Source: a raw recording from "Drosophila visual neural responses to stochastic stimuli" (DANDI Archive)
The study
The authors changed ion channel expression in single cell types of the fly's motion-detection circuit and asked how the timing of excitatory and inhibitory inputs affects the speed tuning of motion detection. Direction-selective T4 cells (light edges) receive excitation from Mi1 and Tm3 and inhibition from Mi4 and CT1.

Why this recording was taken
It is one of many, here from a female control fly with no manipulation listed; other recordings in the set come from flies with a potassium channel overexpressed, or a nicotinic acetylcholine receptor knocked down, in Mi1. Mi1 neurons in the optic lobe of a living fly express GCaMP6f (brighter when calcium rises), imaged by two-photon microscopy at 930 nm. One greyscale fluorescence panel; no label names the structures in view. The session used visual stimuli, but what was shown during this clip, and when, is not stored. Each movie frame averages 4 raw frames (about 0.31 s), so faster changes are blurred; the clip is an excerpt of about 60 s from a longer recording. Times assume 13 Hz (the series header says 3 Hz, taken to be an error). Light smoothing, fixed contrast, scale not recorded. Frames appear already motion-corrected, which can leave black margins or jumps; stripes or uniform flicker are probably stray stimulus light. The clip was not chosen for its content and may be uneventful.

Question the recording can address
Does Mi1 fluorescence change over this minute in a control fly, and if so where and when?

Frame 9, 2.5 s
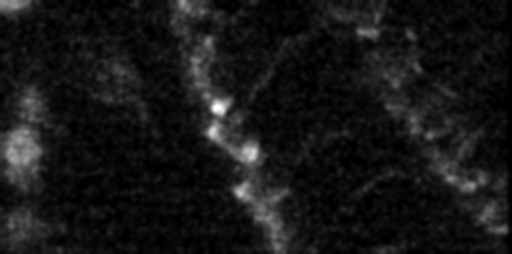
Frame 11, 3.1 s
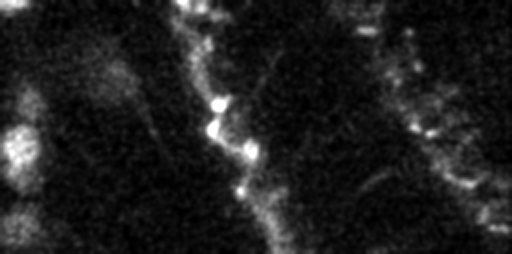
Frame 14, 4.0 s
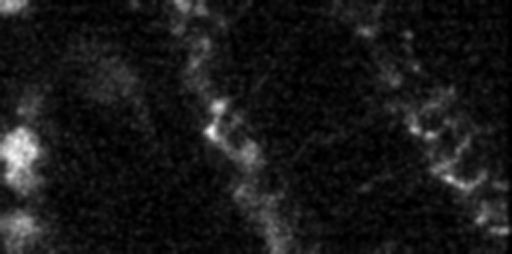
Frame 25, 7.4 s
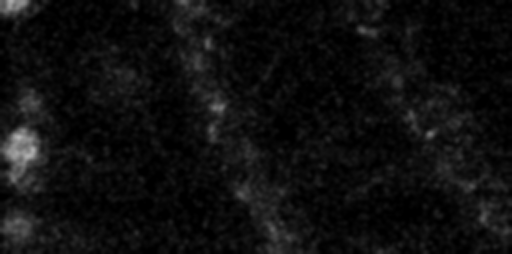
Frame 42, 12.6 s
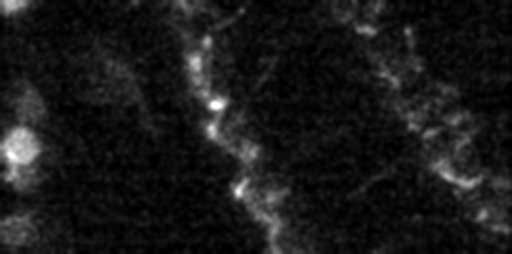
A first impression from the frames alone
The deeper arbor layer seems to hold its calcium longer than the outer layer. Seen: at 4.0 s the parallel band still has bright, crisp puncta while the middle-band beads have already dropped. The same mismatch appears at 15.1 s, at 24.3 s (mainly the lower branch), at 44.3 to 45.8 s and at 54.5 s. The summary says only that both bands rise at the same times and does not describe a layer difference in decay. Inference: local calcium clearance, channel complement or synaptic input may differ between Mi1 layers, so calcium in one neurite layer need not report the duration of the signal delivered to T4. A relay order of outer arbor, deeper arbor and soma would also change how the somatic lag is read. Caveats: bead saturation, different starting contrast, and small tilt that sharpens one band only.

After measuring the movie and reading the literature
No clear extra calcium hold in deeper layer
In one fly's Mi1 visual neurons the deeper branches look brighter than the outer ones in 5 of 6 picked moments of fading, but over six responses the fall times of the two layers do not differ measurably, and the deeper branches are also relatively brighter before responses start.

What could not be tested comes first: the same neuron could not be followed from outer to deeper arbor, the stimulus is unknown, and the 13 Hz frames are averaged by four. One result goes against my reading: the deep band's mean level after the outer peak is higher in 6 of 6 cycles (+0.06 of peak, CI -0.02 to 0.13, p=0.03).

Mi1 neurons carry the light-increment signal to T4 cells. The movie shows cell bodies, an outer arbor band and a deeper band (M1 and M5 inferred from position). Both brighten about every 10 s, six times. The first reader saw the deeper band stay bright while the outer beads dimmed. In 5 of 6 named frames that is what the pixels show, for example 0.66 against 0.31 of peak at 4.0 s; at 54.5 s it is not there.

As a difference in decay it does not stand. Time to half-decay is longer in the deep band in 3 of 6 cycles and shorter in 3; the mean is +0.16 s (CI -0.33 to 0.65) and 0.0 s without cycle 1. Centroids differ by +0.10 s (CI -0.06 to 0.26, 4 of 6). An exponential-filter test gives a net slowing between -0.10 and +0.20 s depending on the mask; for the hand-drawn masks the interval is -0.20 to 0.10 s. The same test recovers simulated slowing of 0.2 and 0.4 s. Some masks lean deep-slower: +0.24 s at 4 of 7 peaks, and +0.26 and +0.50 s in sub-regions, neither significant. These intervals leave room for a small effect.

The most telling control is timing. The deep band is relatively brighter in 30 of 48 falling-phase frames but in 41 of 48 frames before onset. Its excess is therefore not specific to decay; a smaller relative amplitude (dF/F0 2.35 against 3.29) would make background activity a larger share of its peak. Position along a band matters as much as layer: mean net tau is 0.28 s in size both within and between bands. Focus may add to this (r = 0.68 with sharpness), although removing displaced frames made the excess larger (+0.10).

In other movies, 1 of 5 (a control) shows deep-slower net tau clear of zero, two more lean that way with intervals reaching zero, one shows none and one leans opposite.

The source paper could not be opened. In C2 and C3 neurons, layer kinetics are reported similar. I conclude, for this one fly, that a layer-wide longer calcium hold is not supported; a small one is not excluded.

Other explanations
1. True slower clearance or different input in the deeper layer: for, late excess 6 of 6 cycles, other2, and weaker leans in other5 and other3; against, half-decay 3 of 6, excess also before onset, other6 leans the other way and other4 shows none. Mechanism untested. About 15%, nearly all for a small effect.
2. Column-specific stimulus timing: for, within-band spread equals between-band spread; stimulus unknown, so inferred. Contributor, about 0.7.
3. Focus or tilt: quiet deep level tracks its sharpness (r=0.68; outer 0.42), ripples shared by both bands (r=0.90). Against: removing displaced frames enlarges rather than removes the mean excess (+0.06 to +0.10). Contributor, about 0.4; real shared activity would also give these correlations.
4. Lower relative amplitude in the deep band (dF/F0 2.35 vs 3.29), which makes pre-onset activity and ripple a bigger fraction of peak: fits the 41 of 48 control. About 0.5 as contributor.
5. Clipped beads: unlikely, results alike with clipped pixels in or out.
6. Relay outer, deeper, soma: soma lag 0.25 s is seen; no outer-to-deep step is resolved.

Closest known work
Nearest opened: PMC13211874 (passages). GCaMP6f in C2 and C3 feedback neurons in M1, M5, M8, M9 and cell bodies: larger amplitude in M1, similar kinetics. Same: layer comparison of calcium kinetics in columnar medulla neurons, and no kinetic difference. Differs: not Mi1, known full-field flashes. What is left as new here: only an underpowered null for Mi1 in one fly.
PMC6079023 (passages): Mi1 calcium in layers 8-10 only, ex vivo.
PMC7485980 (passages): no Mi1 layer kinetics.
PMC4205119 (abstract only): retinal bipolar terminals of one cell differ in calcium kinetics with size.
PMC6664352 (abstract only): review of compartment differences in calcium signals.

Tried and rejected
Tests needed and run: half-decay from onset and own peak, 25/30% decay, centroid, lag, exponential filter both ways with bootstrap, leave-one-cycle-out, displaced-frame removal, clipped pixels in/out, several masks, segments, roughly matched columns, pre-onset control, simulated and soma positive controls, five other movies. Not possible here: 13 Hz traces, same-cell tracing, known stimulus. The 30% decay time is longer in the deep band (4.24 vs 2.51 s), through late bumps re-crossing the threshold; it counts against me at face value. Leave-one-out: dropping cycle 1 gives forward tau 0.0, reverse 0.20; dropping cycle 6 gives 0.15 and 0.10. Outer beads vs outer low shows a similar asymmetry (0.20 vs 0.0), so such an asymmetry need not be a layer effect.
Raw-data handling: 4-frame averaging could hide differences below 0.3 s but would not by itself make one band slower; the 60 s excerpt gives only six cycles; a single optical plane can mix focus with level; fixed contrast clips beads, tested.

